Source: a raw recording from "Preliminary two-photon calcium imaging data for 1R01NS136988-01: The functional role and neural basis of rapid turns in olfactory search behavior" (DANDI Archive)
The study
In the Drosophila central complex, GLNO neurons relay self-motion information through the paired noduli to the EPG compass neurons, which track heading. The authors image left and right GLNO neurons in tethered flying flies during mechanical or visual stimulation simulating rotation at different speeds, to ask how mechanosensation helps estimate self-rotation during rapid flight turns (saccades).

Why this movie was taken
It is one of many sessions in the collection, here with mechanosensory stimulation, in a 3-day-old female (sub-14; UAS-GCaMP7f; UAS-tdTomato x R76E11-Gal4). Left panel: GCaMP7f, brighter with calcium. Right panel: tdTomato, an activity-independent reference, same field. Channels were assigned from their dynamics because the file's labels appear swapped. The two noduli lie one above the other; which is the fly's left is not stated. The clip is 59.69 s (157 frames, about 0.38 s apart), an excerpt (raw frames 472-1413 of 2275), each frame averaging 6 raw frames taken at about 15.7 Hz, so faster changes are blurred. Background subtracted, lightly smoothed, fixed contrast per panel; no motion or bleaching correction by those who made the clip. Stimulus times, wing movements and scale are not available.

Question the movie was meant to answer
Does GLNO calcium in the two noduli change during mechanosensory stimulation in flight, and how do the two sides compare, judged against the tdTomato reference?

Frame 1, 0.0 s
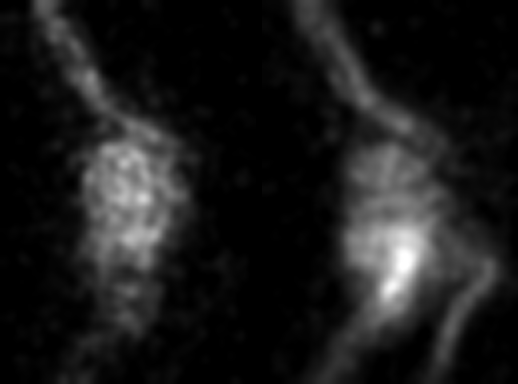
GLNO neurons carry information about the fly's own rotation from the lateral accessory lobe and gall into the paired noduli. In other work, PEN neurons receive input there and move the EPG heading bump around the compass, so a left-right difference in noduli activity can report turn direction and speed. The recording tests whether mechanosensory input during tethered flight drives this pathway, and whether the two sides respond alike or oppositely.

The GLNO arbors fill two adjoining noduli, and cable-like neurites run past and into them. At the start, calcium already looks unequal. GCaMP7f is strong and finely mottled in the upper nodulus, next to the thick neurite bundle, and weak in the lower one. tdTomato shows the reverse, with moderate label in the upper nodulus and an intense core in the lower, so the lower side's low calcium signal is unlikely to come from missing arbor or a poor focal plane. Relative to the reference, the upper GLNO neurons are probably more active, perhaps reflecting a turn-related or tonic imbalance. However, the two reporters can be expressed in different proportions, so one frame cannot establish a resting bias. Whether a stimulus is already on is unknown.

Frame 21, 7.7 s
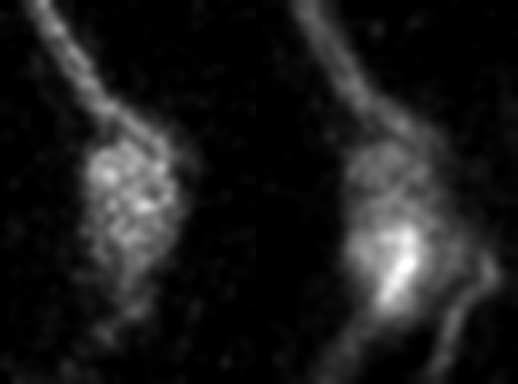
The GLNO neurons of the two noduli repeatedly trade activity over a second or two, so the left-right balance is dynamic. GCaMP7f is concentrated in the upper nodulus at 1.1 s and surges there at 1.9 s while the lower also rises. Calcium has moved to the lower one by 2.7 s, and the lower still leads at 3.8 s. The upper side leads from 5.0 s and the lower again at 6.1 s. Both are bright at 6.5 s, then the upper surges at 7.3 s and still leads at 7.7 s as the lower fades. tdTomato keeps its distribution throughout, so movement or focus drift is a poor explanation. The opening imbalance was therefore a momentary state, not a fixed bias.

The swaps fit opposing rotation signals reaching the two sides, probably through mechanosensory or turn-related inputs of opposite sign, perhaps with mutual inhibition. The joint rises at 1.9 and 6.5 s show that the sides are not strictly reciprocal. Because both sides rise within the same frame, leftover indicator signal cannot explain them; a brief shared drive could, or two opposite bouts too close together to resolve. Without stimulus times, evoked and self-generated turn signals cannot be separated.

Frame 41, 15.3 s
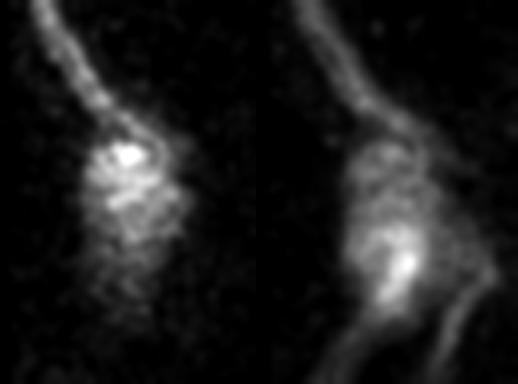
The GLNO neurons swap dominance twice more, but this time the handover passes through a quiet state. The lower nodulus takes over by 8.8 s and still leads at 10.3 s as the upper fades. The lower then loses calcium over about a second while the upper stays low, so GCaMP7f is low in both by 11.5 s. Calcium returns in the upper nodulus alone by 11.9 s and stays high through 15.3 s. tdTomato stays strong at 11.5 s, so the joint dip is a real fall in activity. Its slight variation in the upper nodulus, which follows GCaMP7f there and is probably bleed-through, is far smaller.

With both sides high earlier and both low here, opposing turn signals probably ride on a shared drive or pass through a gap in stimulation; mutual inhibition alone would not predict joint silence. The upper side's lead of about 3.4 s needs sustained or repeated input, since GCaMP7f loses half its signal in about 0.28 s in fly neurons (PMC10060165).

Calcium in the thick neurite bundle falls and recovers with the upper nodulus, suggesting that it carries mainly that side's GLNO neurites.

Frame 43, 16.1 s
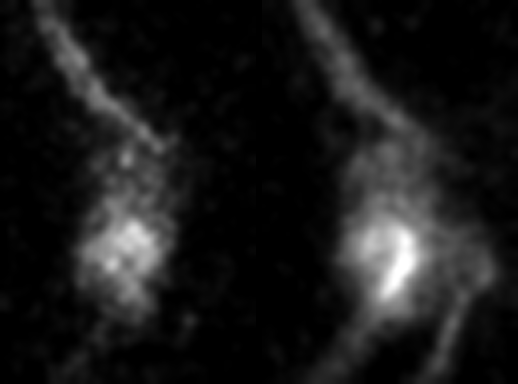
The GLNO neurons hand activity from the upper nodulus to the lower one in under a second, this time without the quiet state seen at 11.5 s. By 15.7 s calcium in the upper nodulus has collapsed to a level close to that in the lower one, where it is beginning to rise. By 16.1 s the lower clearly leads and only faint puncta remain in the upper. tdTomato keeps its layout, with changes too small to explain a reversal.

The upper side loses about 60% of its signal above its lowest level in one 0.38 s frame. That is about as fast as GCaMP7f itself decays in fly neurons (half-decay about 0.28 s, PMC10060165), so its sustained drive probably ended abruptly; active inhibition is possible but not required. The overlapping fall and rise fit one signed rotation signal reversing, such as a change in stimulus direction or a self-generated turn. A joint drop in shared drive would not raise the lower side.

The thick bundle dims later and less than the upper nodulus, probably because its neurites clear calcium more slowly than the arbor they feed.

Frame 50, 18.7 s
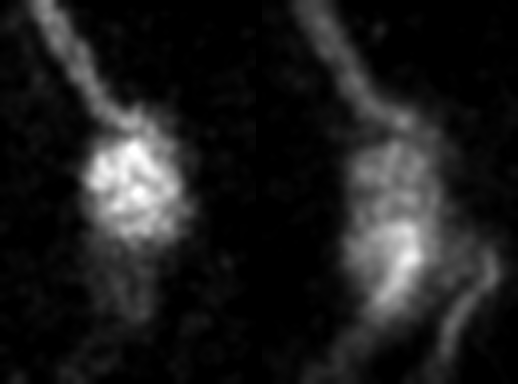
The GLNO neurons return dominance to the upper nodulus, but only after the lower side has faded and partly recovered. GCaMP7f falls in the lower nodulus until both sides are low at 16.8 s, rises in both by 17.6 s, and favours the lower again at 18.0 s. The upper then catches up by 18.4 s and strongly dominates at 18.7 s, when the lower is nearly dark.

The early low phase and joint rise again suggest a drive shared by both sides. The final reversal, one side surging as the other collapses within about 0.4 s, instead suggests opposing rotation inputs. The lower side's drop is faster than GCaMP7f decay alone would predict, which favours active inhibition. tdTomato's lower core dims at 18.7 s and its upper arbor brightens, in step with calcium, so a little GCaMP7f signal probably bleeds into the reference; the lower arbor remains clearly labelled and the neighbouring neurite does not move.

Calcium in the thick bundle, low by 16.8 s, rises with the upper nodulus at 18.7 s, as expected if it carries that side's neurites.

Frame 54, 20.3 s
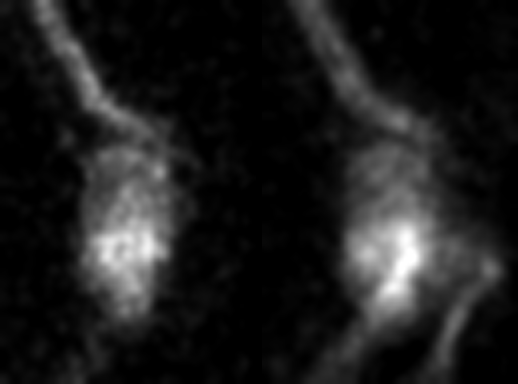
The GLNO neurons hold their imbalance for about a second, then reverse it. Calcium stays high in the upper nodulus and very low in the lower through 19.5 s, so that side's input was probably maintained or repeated while the lower side received little drive or was inhibited. By 19.9 s the upper arbor is fading as the lower begins to rise, and by 20.3 s GCaMP7f is concentrated in the lower nodulus. This overlapping exchange, without a shared quiet phase, resembles the handover at 16.1 s and again fits a signed rotation signal changing direction, whether stimulus-driven or self-generated.

tdTomato in the lower core also brightens, mirroring its dip at 18.7 s. Since neighbouring neurites stay in place, modest GCaMP bleed-through is the likeliest cause, and the change is much smaller than the calcium reversal.

The thick bundle stays bright after the upper nodulus falls, again pointing to slower calcium clearance in the neurites than in the arbor.

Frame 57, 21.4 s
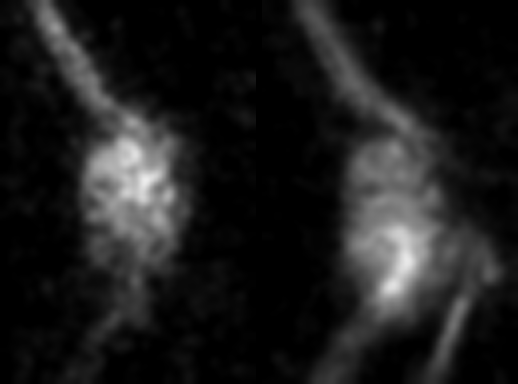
The GLNO neurons return activity to the upper nodulus after the lower side has led for less than a second. The lower arbor still holds most of the calcium at 20.7 s. By 21.0 s GCaMP7f has surged through the upper arbor while the lower retains a weaker signal, and by 21.4 s the lower has faded further. The rise is therefore quicker than the fall, and the lower side's tail fits calcium clearing and GCaMP7f decay after its drive ended; active inhibition is possible but not required. Again there is no shared quiet phase, which probably means the rotation signal switched sign directly.

The tdTomato core dims by 21.4 s about as much as GCaMP bleed-through would predict, and the neighbouring neurite keeps its position, so tissue movement contributes little to this reversal.

Calcium in the thick bundle changes little through this reversal, so it is a poor readout of the upper nodulus at this speed, probably because it smooths over successive bouts.

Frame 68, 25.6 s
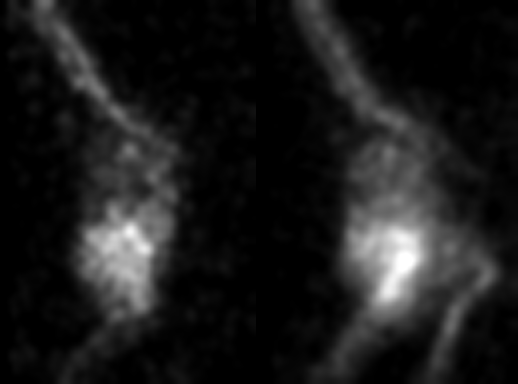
The GLNO neurons let upper-side dominance weaken and recover once before handing activity fully to the lower nodulus. The upper arbor fades from 21.4 to 22.2 s, and by 23.0 s GCaMP7f is moderate in both, slightly favouring the lower. The upper leads again from 23.7 to 24.9 s. By 25.6 s the lower arbor is bright and only scattered puncta remain above.

The near-balance at 23.0 s suggests that the left-right difference can take intermediate values, as expected if it encodes turn strength as well as sign, rather than flipping between two fixed states. A brief reversal blurred by GCaMP7f decay could look similar. The final exchange, within about 0.75 s, again fits a rotation signal changing sign.

tdTomato brightens in the lower core at 25.6 s, probably through bleed-through or slight movement, but its upper arbor persists, so the upper calcium loss is real.

Calcium in the thick bundle shrinks to a thinner strand while tdTomato stays broad, so some of its neurites probably follow the upper side.

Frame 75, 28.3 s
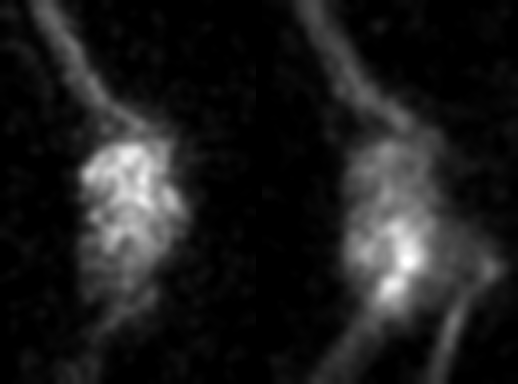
The lower-side GLNO neurons give two bouts separated by a short upper-side response before the upper side takes over. GCaMP7f in the lower nodulus fades from 26.0 to 26.8 s, when the upper is still near its lowest level. At 27.2 s the upper arbor brightens until the two sides are nearly equal, while the lower has fallen only a little further. The lower then rises again by 27.5 s and peaks at 27.9 s as the upper drops back. The upper side therefore received a weak, brief input in the gap, as a small opposite turn between two same-direction turns could produce. Release from inhibition as the lower side waned could also explain it, so this event does not decide between the two.

By 28.3 s calcium has surged through the upper arbor within about 0.4 s, while the lower keeps an intermediate signal. That residue fits GCaMP7f decay after the drive switched sides.

The tdTomato core dims at 28.3 s in step with lower calcium, probably through bleed-through, and the change is far smaller than the calcium reversal. Calcium in the thick bundle broadens again with this surge, supporting its link to the upper side.

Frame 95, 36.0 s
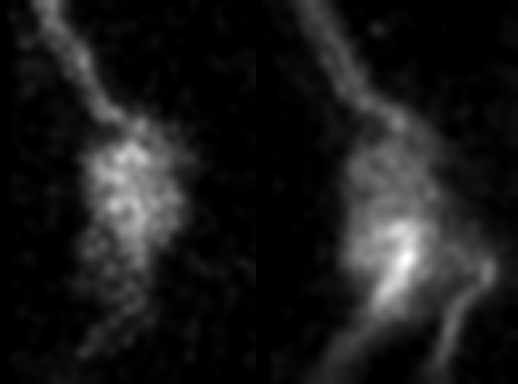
The GLNO neurons alternate rapidly between the noduli, then fall quiet together before the upper side returns. Calcium is shared at 29.5 s, strongest in the lower nodulus beside its border with the upper, and the lower leads by 29.8 s. It is concentrated in the upper arbor at 30.6-31.0 s, and the lower leads at 31.4 s. The upper regains a moderate lead at 32.1 s, the lower leads again at 32.5 s, and the upper holds from 32.9 to 34.1 s. The lower takes over by 34.4 s, both sides are low at 35.6 s, and the upper leads by 36.0 s.

The mixed state at 32.1 s lies between lower-side bouts at 31.4-31.8 and 32.5 s, so much of its lower signal is probably residue as a short upper input arrives; it is weak evidence for a held intermediate value. The quiet moment at 35.6 s, like the one at 11.5 s, shows that one side can wane before the other is driven. tdTomato stays nearly fixed while dominance reverses, so movement is not the cause.

The thick bundle thins at 34.8 s and brightens again by 36.0 s, supporting its link to the upper side. The neurite below the lower nodulus shows calcium at 36.0 s, after that side's peak, so it may also clear slowly.

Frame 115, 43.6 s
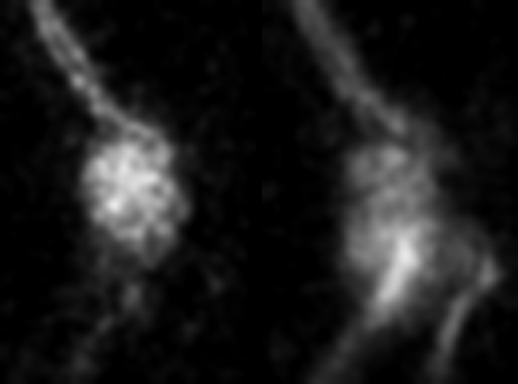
The GLNO neurons keep reversing their balance, while the total activity of the two sides varies separately. GCaMP7f leads moderately in the upper nodulus at 37.1 s, is nearly even at 37.9 s, and dominates the upper at 38.6-39.0 s. At 39.4 s the two sides are level and moderate; both then rise by 39.8 s, with the lower slightly ahead, and the upper peaks at 40.2 s while the lower stays high. The upper leads at 40.9 s, the lower at 42.1 s and more weakly at 42.5 s, and the upper strongly by 43.6 s.

The high state at 39.8-40.2 s is not residue from an earlier bout, because both sides were climbing. It fits a brief shared drive added to a signed rotation signal, or opposite bouts packed within a frame. By contrast both sides fall together at 42.5 s.

tdTomato's lower core narrows and dims at 43.6 s, a change too small to explain the near-loss of lower calcium. The thick bundle dims at 42.5-42.9 s and brightens at 43.6 s as two strands, strengthening its link to the upper side. The connectome holds only four GLNO neurons (PMC9477501), so the strands are perhaps that side's pair. Faint calcium persists in the neurite below the dark lower arbor, consistent with slower clearance.

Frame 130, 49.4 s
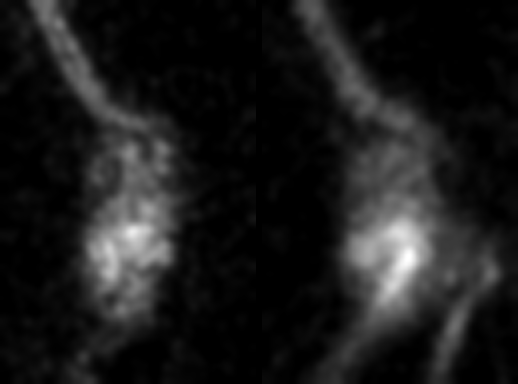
The GLNO neurons pass through two strong joint rises, which then resolve into upper-side dominance before the lower side takes over. GCaMP7f is nearly even and moderate at 44.4 s, then jumps in both noduli by 44.8 s. The lower leads at 45.2 s and both subside by 45.5 s. The upper regains the lead from 45.9 s, and at 46.7 s it is intensely bright as the lower rises with it. The lower then fades through 48.2 s as the upper stays high, and by 49.4 s the lower leads over a weak, patchy upper arbor.

At 46.7 s the lower side had already faded and then rose afresh, so this is new drive on both sides rather than leftover signal. Each joint rise lasts a second or less, which fits a brief common event, or closely spaced opposite bouts, better than a slow change in flight state. The lower side's later fade needs only loss of input and GCaMP7f decay.

The tdTomato core dims between 46.7 and 48.2 s by more than lost bleed-through would predict, so a slight focus shift may exaggerate the lower side's fade there. The thick bundle brightens and dims with the upper side, again supporting their link.

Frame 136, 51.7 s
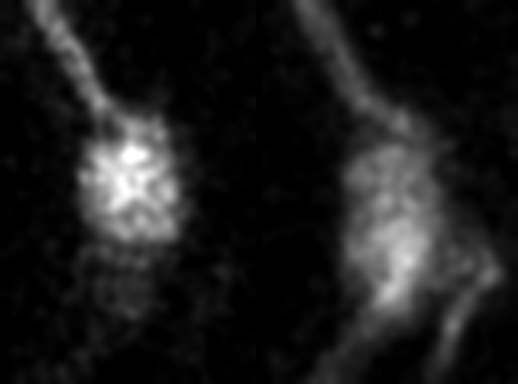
The GLNO neurons shift activity from the lower nodulus to the upper one gradually, in contrast to the abrupt reversals seen earlier. The lower side holds its lead until about 50.1 s while the upper's residue fades, then begins to weaken by 50.5 s, before the upper has clearly risen. At 50.9 s GCaMP7f is moderate and nearly even. The upper leads by 51.3 s and is intensely bright by 51.7 s, when the lower arbor is nearly dark.

The upper side's climb over several frames is slower than the indicator's own rise (half-rise about 0.13 s in fly neurons, PMC10060165), so its input likely ramped or arrived as repeated pulses. A graded rotation signal passing through zero fits, though the even point could simply be decay crossing a new rise.

tdTomato weakens in the lower core and strengthens above as calcium does, while neighbouring neurites barely move, which points to modest bleed-through of GCaMP7f into the reference. The thick bundle's calcium rises with the upper side, again supporting their link.

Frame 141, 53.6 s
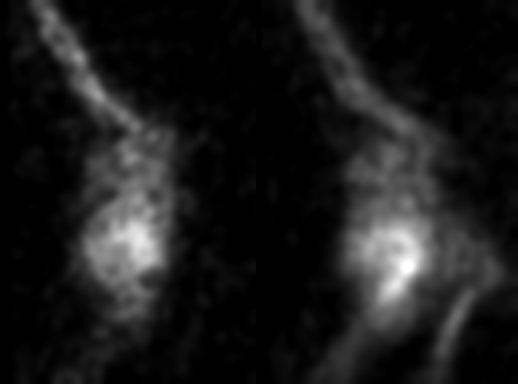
The GLNO neurons hold upper-side dominance for about 0.7 s, then switch both sides together. Through 52.4 s the upper arbor stays intensely bright while the lower fades almost to background, so the upper side's drive was sustained or repeated. By 52.8 s calcium has dropped in the upper and risen in the lower to near balance. Because the lower was almost dark one frame earlier, its signal there must be new drive, not residue. The two sides remain close at 53.2 s, and the lower leads clearly only by 53.6 s, still climbing as the upper fades.

A near-simultaneous start on both sides fits a signed rotation signal reversing. After that first step the upper declines much more slowly than GCaMP7f would decay after its input stopped, so some upper drive probably persisted. The near balance at 52.8-53.2 s is therefore likelier a graded, intermediate state than indicator decay crossing a new rise.

tdTomato again follows calcium, brightening in the lower core and dimming above, which supports modest bleed-through. The thick bundle keeps much of its calcium as the upper arbor fades, consistent with slower clearance.

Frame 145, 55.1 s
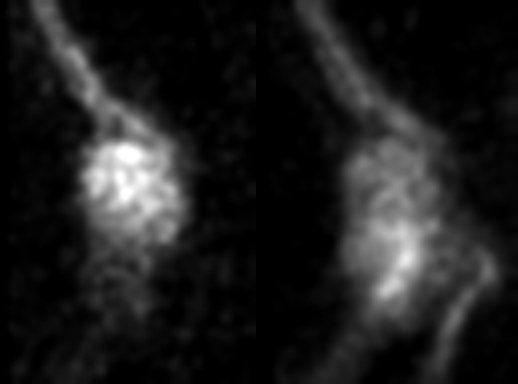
The GLNO neurons return dominance to the upper nodulus, but the lower side starts losing drive first. GCaMP7f still leads in the lower arbor at 54.0 s, then falls there by 54.3 s while the upper stays weak. Calcium is moderate and nearly even at 54.7 s as the upper rises, and by 55.1 s the upper is intensely bright and the lower almost dark. This order differs from the near-simultaneous switch at 52.8 s. It fits drive to the lower side waning before opposite-sign input arrives, as a decelerating rotation or a brief gap between stimuli could produce. The lower side's last drop is quicker than GCaMP7f decay alone would predict, so inhibition may add to it.

The tdTomato core stays bright at 54.3 s although lower calcium has fallen, so bleed-through cannot account for most of its brightness. Its later dimming is about what lost bleed-through predicts, and far too little to explain the upper surge.

Calcium in the thick bundle reaches its low at 54.3 s, after the upper side's fall, and returns with the surge as two strands, supporting a slower-clearing link to that side.

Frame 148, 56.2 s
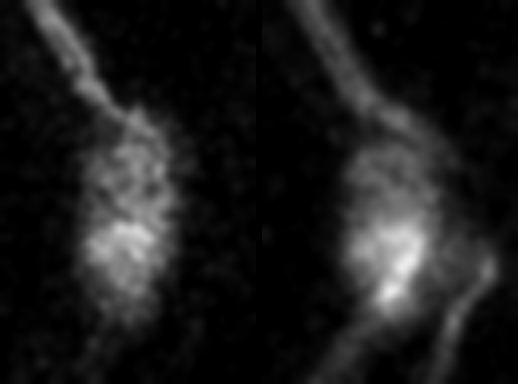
The GLNO neurons hold strong upper-side dominance for about 0.8 s, then reverse it within one frame interval. GCaMP7f stays intense in the upper nodulus and weak in the lower through 55.9 s, although the part of the upper arbor nearest the border is already dimmer. By 56.2 s the upper has dropped to a moderate level and the lower has risen above it. Because the lower was weak one frame earlier, most of its signal must reflect new drive. This near-simultaneous exchange resembles the one at 52.8 s and fits a signed rotation signal reversing, with the upper's remaining calcium probably indicator decay.

The tdTomato core brightens at 55.5 s while lower calcium stays low, so movement or focus can change it without bleed-through. It broadens again at 56.2 s, when bleed-through may add to it.

The thick bundle narrows where it meets the upper nodulus but stays bright farther out, again consistent with slower clearance.

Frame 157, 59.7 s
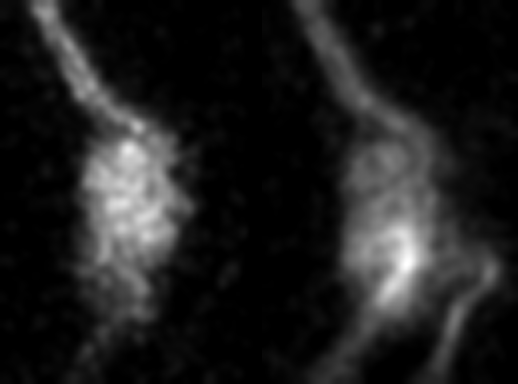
The GLNO neurons give the lower side only a one-frame lead before the upper side retakes it. By 56.6 s the upper nodulus has regained calcium, and at 57.0 s it clearly dominates. The lower leads again by 57.4 s and stays ahead for about a second as the upper fades to a weak residue by 58.5 s. The exchange at 56.2 s was therefore a brief lower-side bout inside a longer upper-side period, as a short opposite turn or stimulus pulse could produce.

By 58.9 s GCaMP7f has surged through the upper arbor while the lower stays bright, and at 59.7 s the upper leads but moderate calcium remains below. The lower side falls more slowly than GCaMP7f decay alone would allow, so some drive to it probably continued, making this another partly joint high. The tdTomato core changes too little to alter that reading. The thick bundle dims, then recovers with the upper side.

Across the clip, GLNO calcium clearly changes in both noduli, mostly in opposition but with joint rises and dips. Without stimulus times, mechanosensory responses cannot be separated from self-generated turn signals.

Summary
GLNO neurons bring self-rotation information into the paired noduli. In other work they feed the PEN neurons (PMC9477501), whose calcium flip-flops between the noduli as walking flies turn (PMC5440168). Here GLNO calcium traded sides throughout, with about 30 clear changes of lead at irregular intervals and leads from under half a second to about 3.4 s. The upper nodulus led at 0.0 s, the lower by 2.7 s, and neither bias was fixed. Some handovers were fast and overlapping (15.7-16.1 s, 19.9-20.3 s). Others were gradual (50.1-51.7 s, 52.8-53.6 s) or began with one side fading (54.0-55.1 s). One reversal failed: the upper side lost its lead at 56.2 s and had it back by 57.0 s.

The two sides were not strictly reciprocal. Both were low at 11.5, 16.8 and 35.6 s. Both were high at 6.5, 40.2, 44.8, 46.7 and 58.9 s, for about a second or less each time. Several of these highs began with both sides rising in the same frame, so lingering indicator signal is not enough to explain them.

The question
Partly. GLNO calcium clearly changes in both noduli, mostly in opposition (correlation about -0.6). The upper is strong and the lower nearly dark at 18.7 and 51.7 s, and the lower leads at 16.1, 20.3, 25.6 and 53.6 s. Joint changes at 11.5 and 44.8 s show that opposition is incomplete. tdTomato keeps both arbors labelled and neighbouring neurites in place. Its small fluctuations mostly follow GCaMP7f in the same nodulus, as bleed-through would, apart from a possible slight focus shift near 47 s; they cannot explain the reversals. Another fly from this dataset, shown visual yaw motion, has the same opposition, so the alternation does not itself identify mechanosensory drive. Without stimulus and wing records, the movie cannot show that mechanosensory input caused it, that flight was continuous, or which side prefers which direction.

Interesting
1. Total activity varies partly separately from the left-right difference (11.5, 40.2, 44.8, 46.7 s). A brief shared drive may add to a rotation signal. Moderate confidence, because opposite bouts within one averaged frame could mimic joint rises. Test: relate the sum and difference at full frame rate to wingbeat amplitude and stimulus.

2. Loss of activity on one side does not immediately activate the other. The lower side faded from 10.7 to 11.5 s while the upper also fell, and from 16.1 to 16.8 s the upper stayed low. At 27.2 s, however, the upper did rise briefly as the lower waned. Simple release from mutual inhibition is therefore not enough, but some inhibition remains possible. Low confidence, from few events. Test: silence GLNO neurons on one side optogenetically and image the other, with and without stimulation.

3. Thick-bundle calcium behaves like a slowed copy of the upper nodulus, lagging by a few tenths of a second (16.1, 20.3, 56.2 s), with almost no independent contribution from the lower. The bundle probably carries that side's GLNO neurites, which clear calcium more slowly than the arbor. Moderate confidence. Test: label single GLNO neurons and image bundle and arbor faster after brief stimuli.

